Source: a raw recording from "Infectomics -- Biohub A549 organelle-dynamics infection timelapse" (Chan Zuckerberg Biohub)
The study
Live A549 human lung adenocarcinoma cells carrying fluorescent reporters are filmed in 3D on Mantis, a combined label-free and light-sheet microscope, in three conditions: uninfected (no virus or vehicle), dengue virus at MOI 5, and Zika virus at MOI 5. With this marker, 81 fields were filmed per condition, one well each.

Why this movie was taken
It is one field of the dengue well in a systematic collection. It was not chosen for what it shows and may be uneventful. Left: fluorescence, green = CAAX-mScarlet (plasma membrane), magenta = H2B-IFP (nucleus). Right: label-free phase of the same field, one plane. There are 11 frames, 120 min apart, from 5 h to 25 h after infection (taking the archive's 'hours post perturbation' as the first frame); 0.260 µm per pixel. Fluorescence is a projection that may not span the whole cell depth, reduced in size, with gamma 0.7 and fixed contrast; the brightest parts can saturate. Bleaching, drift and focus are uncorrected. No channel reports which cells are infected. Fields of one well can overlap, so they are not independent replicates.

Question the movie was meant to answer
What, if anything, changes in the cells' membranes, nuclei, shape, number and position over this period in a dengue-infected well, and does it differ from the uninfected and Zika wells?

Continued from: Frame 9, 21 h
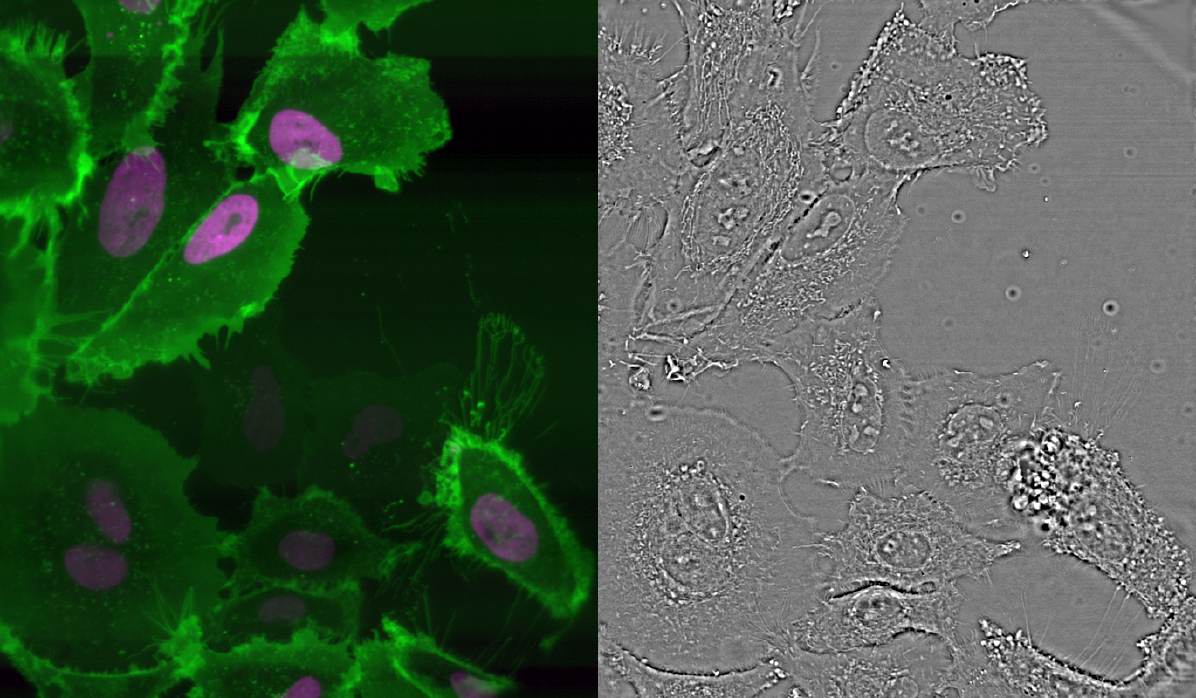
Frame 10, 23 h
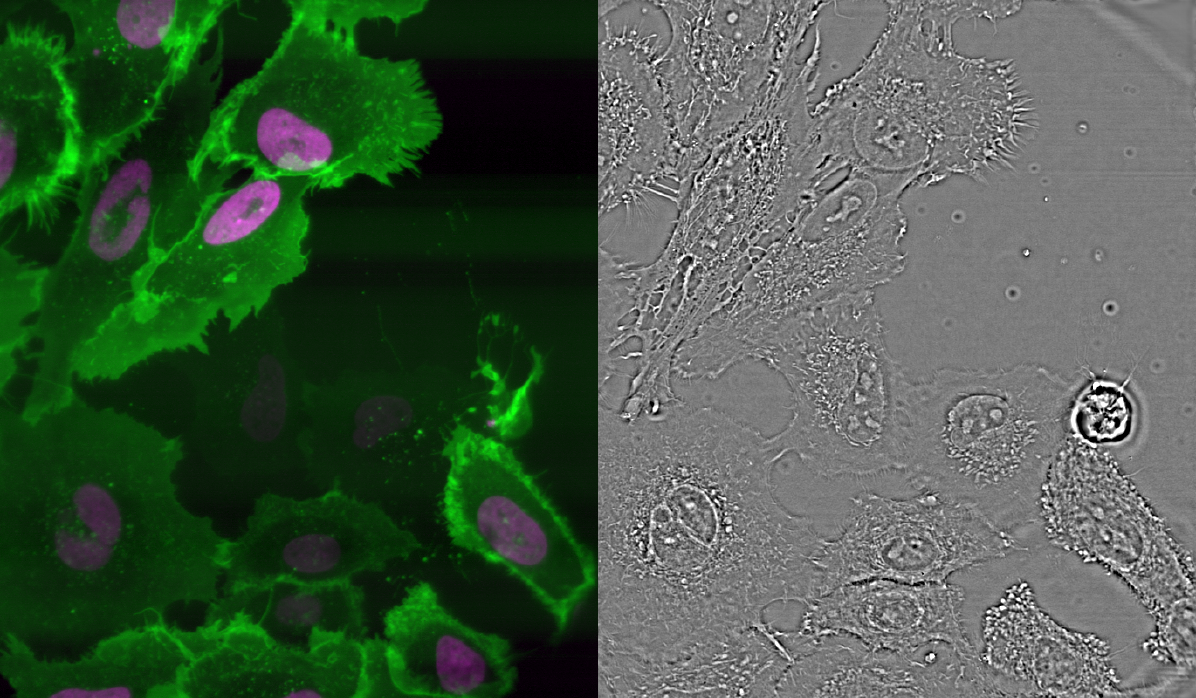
The strongly labelled cell has very probably died. Its cluster of blebs has condensed into one round, refractile body about 15 µm across, smaller than the mitotic cell seen at 11 h, and no daughters have appeared. A crumpled CAAX-rich remnant persists with only a speck of H2B signal nearby, fitting a shrunken corpse, though chromatin above the projected depth could be missed. The adjacent cell stays spread with an intact nucleus, so death has not visibly spread.

The large left-hand upper cell is also changing. It has narrowed and lengthened, and phase shows a coarse, compartmented texture while its CAAX sheet stays continuous. The pale compartments are therefore probably vacuoles or rearranged organelles inside the cell rather than tears through it. Its smooth oval nucleus has become a deep C, with CAAX puncta in the cleft. Clustered organelles, mechanical strain or dengue-remodelled membranes could each cause this.

The binucleate cell's nuclei have swung together and touch at one end, forming a C around CAAX puncta. A small round body with very weak H2B sits at the opening, possibly a micronucleus. The lower cell that drew away at 21 h is now compact and granular, but keeps a smooth-edged nucleus, so it is not clearly dying.

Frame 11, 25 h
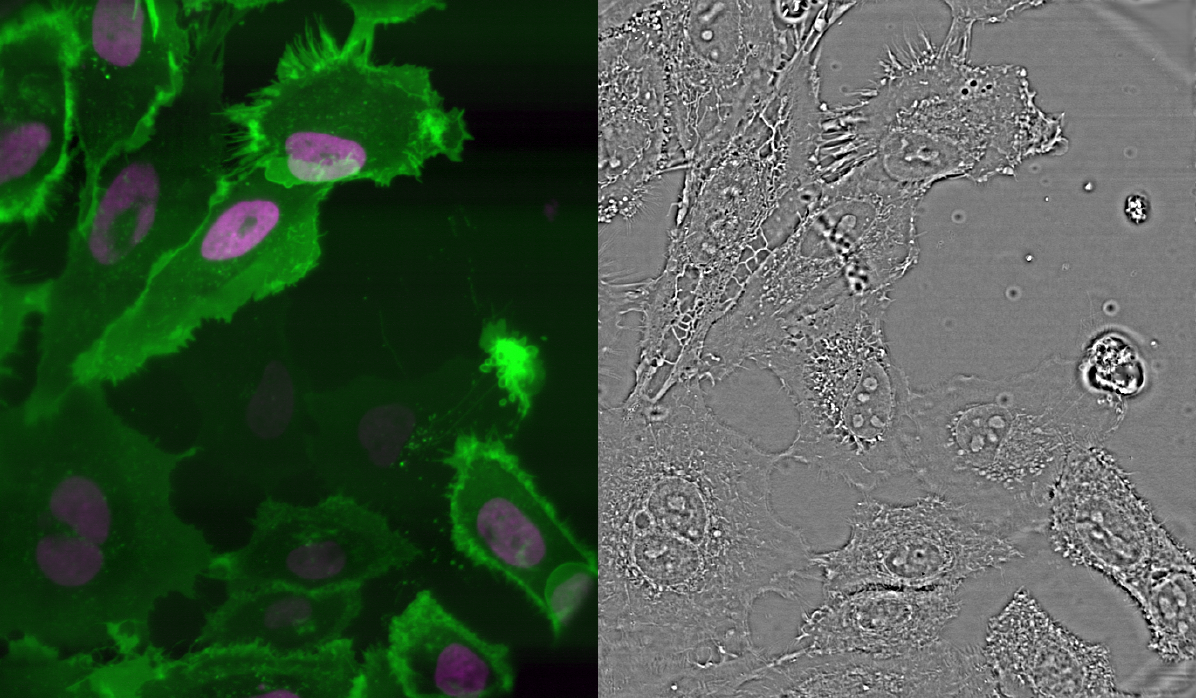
The strongly labelled cell's remains are still changing shape. The CAAX-rich looped fibres have given way to a compact fan edged with small ring-like blebs, lying beneath a less regular refractile body. No nucleus has recovered and no daughters have appeared, so death remains the likeliest reading. A new granular fragment on bare substrate has a faint H2B patch beside it, so it may be chromatin-containing debris, of unknown origin.

The cytoplasm of two cells is becoming coarser. The large left-hand upper cell's phase meshwork has opened into larger pale compartments under a continuous CAAX sheet, and the left-hand dim daughter has filled with coarse granules and dark pits beside its nucleus. Vacuolation, from swollen ER, endosomes or fluid uptake, is the probable cause, and nothing here shows whether dengue drives it.

The nuclear deformations are meanwhile partly reversing: the upper cell's deep C has refilled to a shallower notch, the right-hand dim daughter's nucleus is smoother, and the cleft between the binucleate cell's stacked nuclei has narrowed. This favours changing load on the nuclei over progressive nuclear injury.

The right-hand upper cell has pulled away from its left neighbour, leaving fibres, while its front folded into a ruffled knob. Most cells remain attached at 25 h.

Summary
A549 cells at an island's edge spread, ruffled, crawled and divided by remodelling actin and adhesions. CAAX-mScarlet showed the resulting folds, protrusions and retraction fibres, and H2B-IFP the nuclei. Two upper sisters finished mitosis and respread between 5 and 7 h. A weakly labelled cell rounded at 11 h and had two daughters by 13 h, and the dim, spread cell probably divided between 15 and 17 h. Contacts stayed dynamic: a gap in the upper island opened at 11 h and closed by 15 h, while a spindle-shaped cell crossed the bare substrate.

The strongly labelled cell migrated, stretched at 15 h and released its rear at 19 h. By 21 h it had collapsed into refractile blebs with almost no H2B left, and it had not recovered by 25 h, so it very probably died. Nuclei notched and partly recovered from 13 h on. At 23–25 h the cytoplasm of two cells became coarse and vacuole-like. Most cells remained attached.

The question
The movie answers the question partly. Membranes, shape, position and contacts changed in every interval, and divisions completed by 7, 13 and 17 h. The late changes were one probable death (21–25 h) and cytoplasmic coarsening (23–25 h). In the other fields examined, two further dengue fields also had blebbing refractile bodies by 21–25 h, one with several and one with a few, and in one of them cells turned foamy with vacuoles between 23 and 25 h. The one Zika field had blebbing bodies from 17 h. Two uninfected fields showed neither at 21–25 h; they became crowded, with rough nuclear counts about 1.6- to 2.5-fold higher than at 5 h, against little net change in this field. Nuclear notching does not separate the conditions, since uninfected nuclei were notched and lobed too. This hints at late death and vacuolation in the virus wells, but each condition is one well, density differed, few fields were checked and no marker shows infection. In another study, A549 cells at the same dengue MOI were all infected yet looked normal at 28 h (PMC3966871), so a viral cause is not established.

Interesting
1. Nuclear notches were reversible. The dim cell's nucleus was bean-shaped at 13 h, before it divided, and both daughters' were at 19 h; the large left-hand upper cell's formed a deep C at 23 h and partly refilled by 25 h. CAAX puncta lay in the hollows. Clustered organelles or cytoskeletal load could bend them. I am confident of the shape changes, not the cause. Label lamin, microtubules, Golgi and dengue NS3 or dsRNA, and compare with uninfected cells.

2. That upper cell developed a coarse phase meshwork at 23–25 h under a continuous CAAX sheet, so vacuoles or rearranged organelles are likelier than tears; confidence is moderate. Zika can cause ER-derived vacuolation (PMC6971992), but fluid uptake is also possible. Use ER and lysosome markers, a fluid-uptake dye and the full phase stack in all three wells.

3. The binucleate cell's nuclei stayed together while their axis turned, roughly side by side at 15 h and stacked at 21 and 25 h, with a small, weakly H2B-labelled body beside them by 23 h. Microtubule motors may rotate them as a unit. I am fairly sure of the reorientation, less so of coupling or of a micronucleus. Track them in 3D at short intervals, with dynein inhibition.

